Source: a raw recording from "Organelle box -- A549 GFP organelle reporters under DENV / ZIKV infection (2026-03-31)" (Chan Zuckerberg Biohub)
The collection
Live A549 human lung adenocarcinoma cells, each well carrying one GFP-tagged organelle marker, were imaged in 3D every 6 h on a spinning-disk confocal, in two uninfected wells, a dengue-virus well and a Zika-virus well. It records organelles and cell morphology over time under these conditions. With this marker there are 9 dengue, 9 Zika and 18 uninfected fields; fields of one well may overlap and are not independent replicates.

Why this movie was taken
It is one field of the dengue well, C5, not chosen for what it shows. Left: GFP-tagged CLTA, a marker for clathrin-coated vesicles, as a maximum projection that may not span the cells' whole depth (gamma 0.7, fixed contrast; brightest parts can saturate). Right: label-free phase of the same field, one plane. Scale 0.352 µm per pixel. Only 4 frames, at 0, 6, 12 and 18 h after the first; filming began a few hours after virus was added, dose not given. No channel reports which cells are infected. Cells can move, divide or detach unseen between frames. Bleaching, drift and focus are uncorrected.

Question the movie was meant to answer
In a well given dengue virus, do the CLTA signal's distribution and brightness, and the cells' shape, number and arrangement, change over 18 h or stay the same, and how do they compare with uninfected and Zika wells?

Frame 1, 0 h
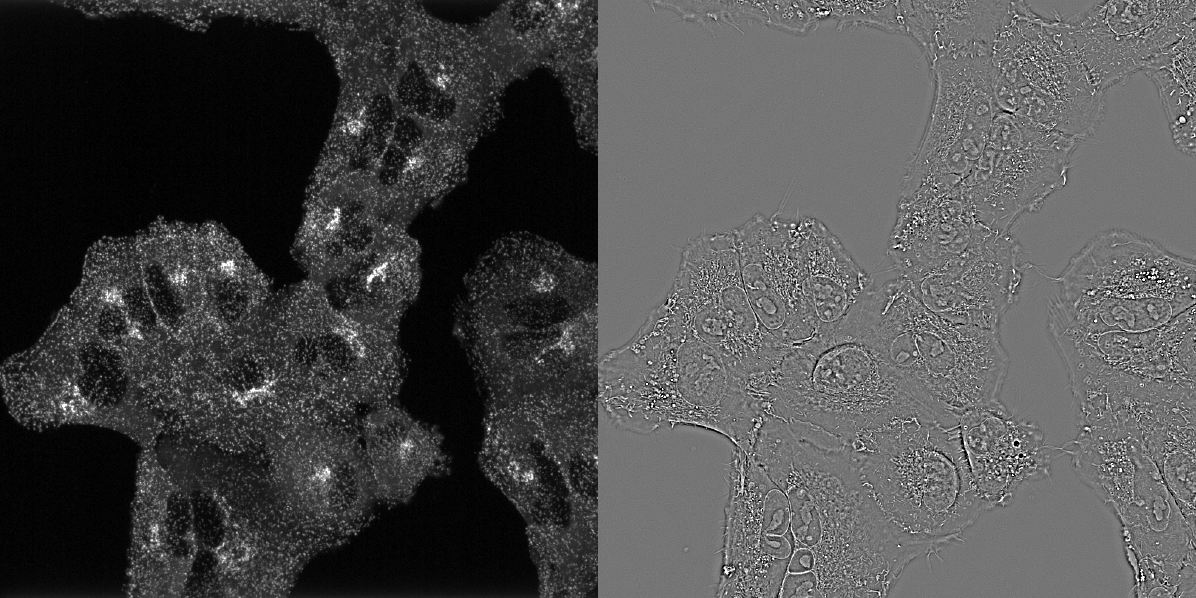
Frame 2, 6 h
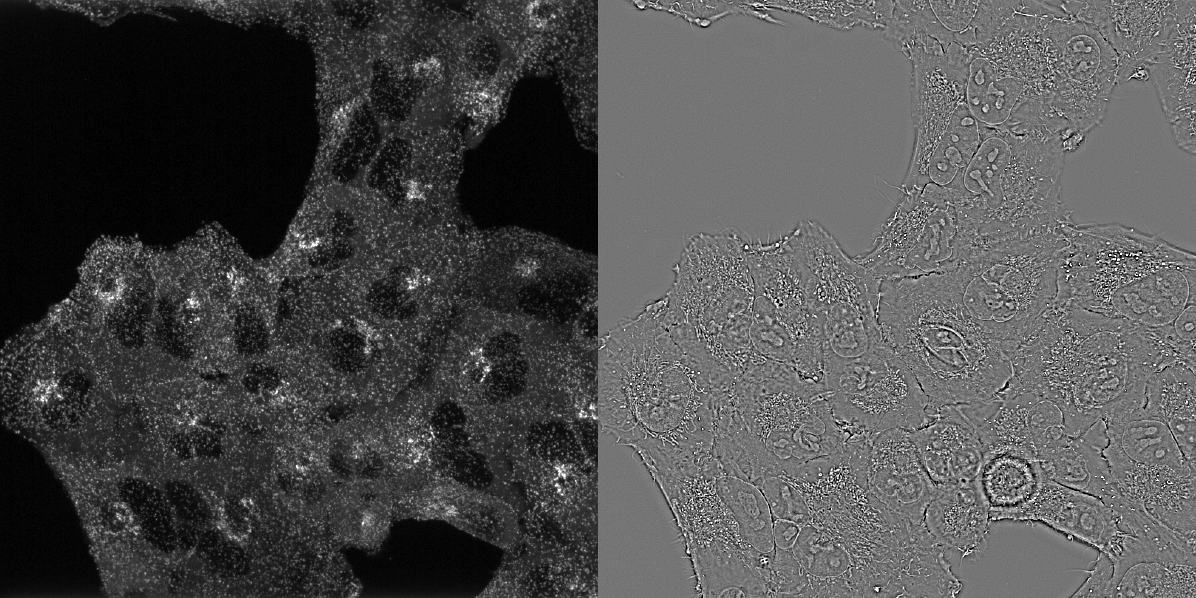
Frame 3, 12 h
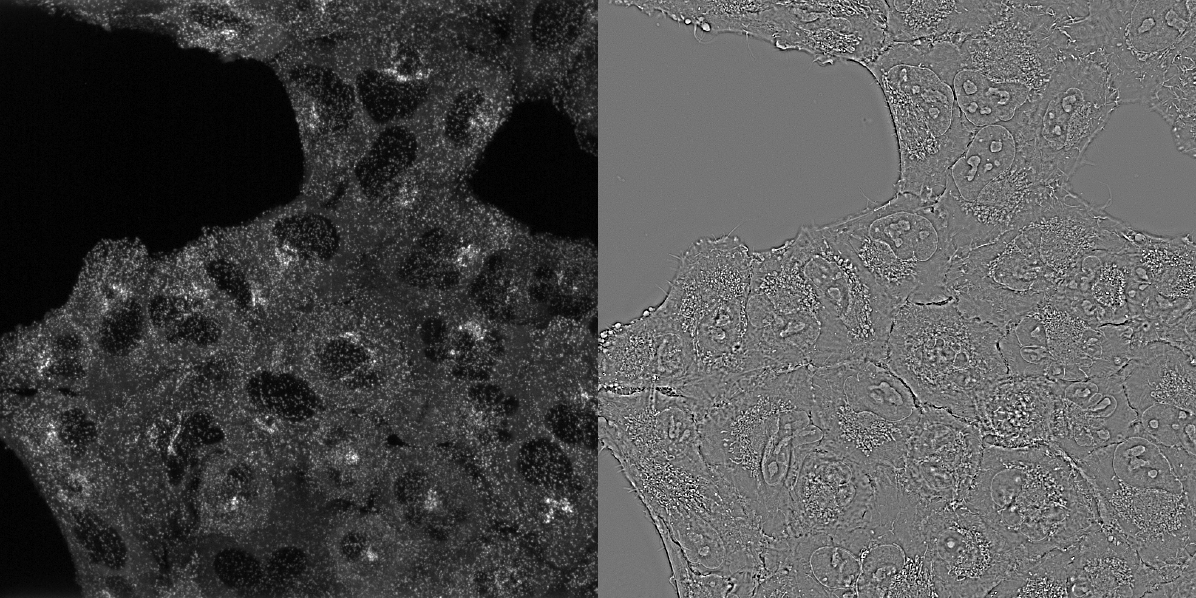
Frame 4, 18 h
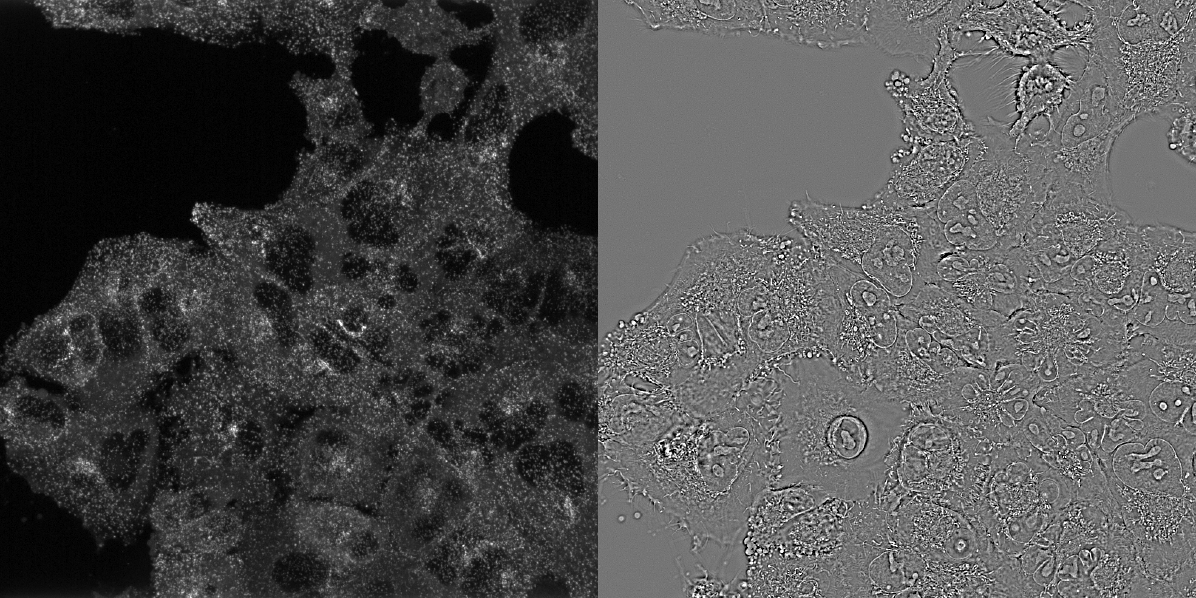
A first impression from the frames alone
Nuclei become petal-like rosettes around a granular centre, with nucleoli kept. Frames show a few deeply split nuclei at 12 h. By 18 h more cells hold smooth, elongated nuclear bodies arranged radially around a granular mass. CLTA-poor areas match them, so these bodies exclude cytosol as nuclei do. Smooth outlines and nucleoli argue against apoptotic fragmentation. Inference: a mass at the cell centre may be indenting one nucleus. Candidates are a compact viral ER factory, a vimentin cage, or a centrosome-centred microtubule or dynein pull. A multilobed nucleus re-formed after failed mitosis is an alternative, and tagged clathrin could contribute because clathrin stabilises spindle fibres. Earlier field comparisons found these shapes commoner in dengue and Zika fields, but the counts were noisy and infected cells are unmarked.

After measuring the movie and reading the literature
Nuclei fold into petals around cell centre
In three filmed fields from wells given dengue or Zika virus, 26 of 100 scored lung-cancer cell nuclei were lobed after 18 hours and 10 looked like petals around a granular centre, but uninfected cells (10 of 110 lobed, at least 1 petal-like) do it too, so a role for the virus is untested.

What cannot be tested comes first. No channel marks infection, DNA, lamina or centrosome, and frames are six hours apart. Virus as cause, petal continuity and folding without mitosis are therefore untested.

The petal nuclei themselves are real. In the dengue field at 18 h, several cells in the crowded central-right sheet carry four or more smooth, rimmed bodies, many with a nucleolus, radiating from a granular mass. Larger petals coincide with CLTA-poor areas in the independent channel, so they look like nuclear lobes or micronuclei rather than debris. One phase plane can make a folded nucleus look split, and a maximum projection can move a CLTA patch into the apparent core; neither would by itself create nucleolated lobes.

In seven of eight hand-picked lobed cells the core is richer in CLTA than the surrounding ring (1.1-2.8; the eighth 0.94), without unlobed controls. CLTA there usually marks the trans-Golgi region near the centrosome (established knowledge), so the nucleus seems to fold around the normal cell centre. A virus factory is possible but not shown; two of the three highest ratios are from uninfected cells.

The shape is not virus-specific: uninfected2_6 has a clear rosette. Its frequency may differ. Nuclei with three or more lobes at 18 h were 9/32, 10/40 and 7/28 in virus fields and 0/27, 3/41 and 7/42 in uninfected fields; rosettes were 10/100 against 1-2/110. At 0 h groups were close (5/66 against 2/75), and one rosette was already scored in the Zika field. Confluence overlapped. Against a firm claim: one well per virus, dependent fields, a partly blind single scorer, a null automatic measure, and uninfected2_6 at 17%.

At one main-movie site an ovoid nucleus pressed on a CLTA crescent at 6 h, lobes ringed a granular mass at 12 h, and a rosette stood there at 18 h. This suggests progressive folding, but it is one site and identity is inferred. A rounded cell near another later rosette keeps failed mitosis open.

Nearest known: Zika and dengue build toroidal viroplasms at the centrosome, and with Zika the nucleus becomes bean-shaped (PMC8699624); dengue toroids mature at 48 h, late for this film. Perinuclear vimentin lobulates A549 nuclei without virus (PMC11647624). What is left as new is the multi-petal form in virus-well A549 fields, which I did not find in print; no paper on this dataset was found.

Decisive: lamin, gamma-tubulin, vimentin and antigen in the same cells, full stacks, ten-minute chromatin movies, and blind counts of all 36 fields and new wells at matched local density.

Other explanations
1) Ordinary A549 lobing that varies between fields and increases with time or crowding, no virus effect (about 45-50%). For: uninfected 2/75 to 10/110, clear rosette in uninfected2_6. Against: similar 18 h confluence (uninfected 0.79, 0.89, 0.91; virus 0.81, 0.82, 0.96) with fewer lobed nuclei. Test needed, local density matching: not done.
2) Multilobed or micronucleated nucleus after failed mitosis (about 20-25%, possibly a subset). For: separate-looking bodies with nucleoli; a rounded cell at 6 h near the later compact rosette; PMC12863304 saw multimicronuclei only after division. Against: graded change at one tracked site. Test needed, frequent chromatin imaging: not available.
3) Overlapping nuclei of neighbours or a syncytium (about 10%). Against: up to about 10 radial bodies round one mass within what looks like one cell. Needs 3D.
4) Apoptotic fragmentation (under 5%). Against: smooth rims, nucleoli, flat cell.
5) Imaging artefact. The phase panel is one plane, so a deeply folded nucleus can look like separate bodies; this could exaggerate separateness. The GFP maximum projection adds puncta over the nucleus, blurs thin petals and could place a CLTA patch above or below a lobe into the apparent core. Neither would by itself create rimmed, nucleolated lobes seen in phase with matching CLTA-poor areas (artefact as whole cause, under 5%).
6) Tagged clathrin: shared by all wells, so it could raise the baseline but not by itself a difference; no untagged cells available.

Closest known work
Nearest, PMC8699624 (opened passages): Zika makes a compact toroidal ER viroplasm beside the nucleus with microtubules, centrosome and Golgi organiser associated; the nucleus is 'typically distorted into a concave bean-like shape'; DENV-2 makes similar toroids, mature at 48 h. Same: viruses, compartment at the cell centre, nuclear indentation. Differs: astrocytoma cells, stained, one concavity; word searches for lobulation, indentation and deformation found no match. Its text cites Figure 1 for the bean shape (figure not seen).
Left as new: multi-petal nuclei, in A549, in virus-well fields, with an apparent stepwise sequence at one site.
PMC13288479 (opened passages): in A549, West Nile and Zika replication vesicles cluster at the MTOC in a vimentin cage; lobing terms not found.
PMC11647624 (opened passages): perinuclear vimentin lobulates nuclei, including TGF-beta-treated A549, without virus. Lobulated A549 nuclei are therefore already known.
PMC10766649 (opened passages): flaviviruses use SUN2; Zika gathers actin, tubulin and vimentin round the nucleus; lobing not reported in the passages read.
PMC12863304 (opened passages): paclitaxel deforms nuclei in interphase via SUN2; multimicronuclei follow division.
PMC13517270 (opened passages): Zika NS3 alone builds a compartment-like structure; lobing not found.
PMC8019731 (not opened, abstract): neutrophil hypersegmentation in H. pylori infection depends on microtubules and dynein.

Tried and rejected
Automatic CLTA-hole segmentation as an objective score: traces nuclei but also cell gaps and puncta, and did not separate conditions beyond frame-to-frame scatter. Virus-specificity of the rosette shape: rejected, because an uninfected cell shows it and the same site is lobed round a CLTA patch at 12 h. At that site the nucleus is lobed at 0 h and ovoid at 6 h, so identity there is uncertain. Global crowding as sole cause: confluence overlaps between groups, but local density was not matched. Not done: counts at 6 and 12 h, a second scoring pass, CLTA ratios in unlobed control cells, and the fields beyond the five-movie limit.

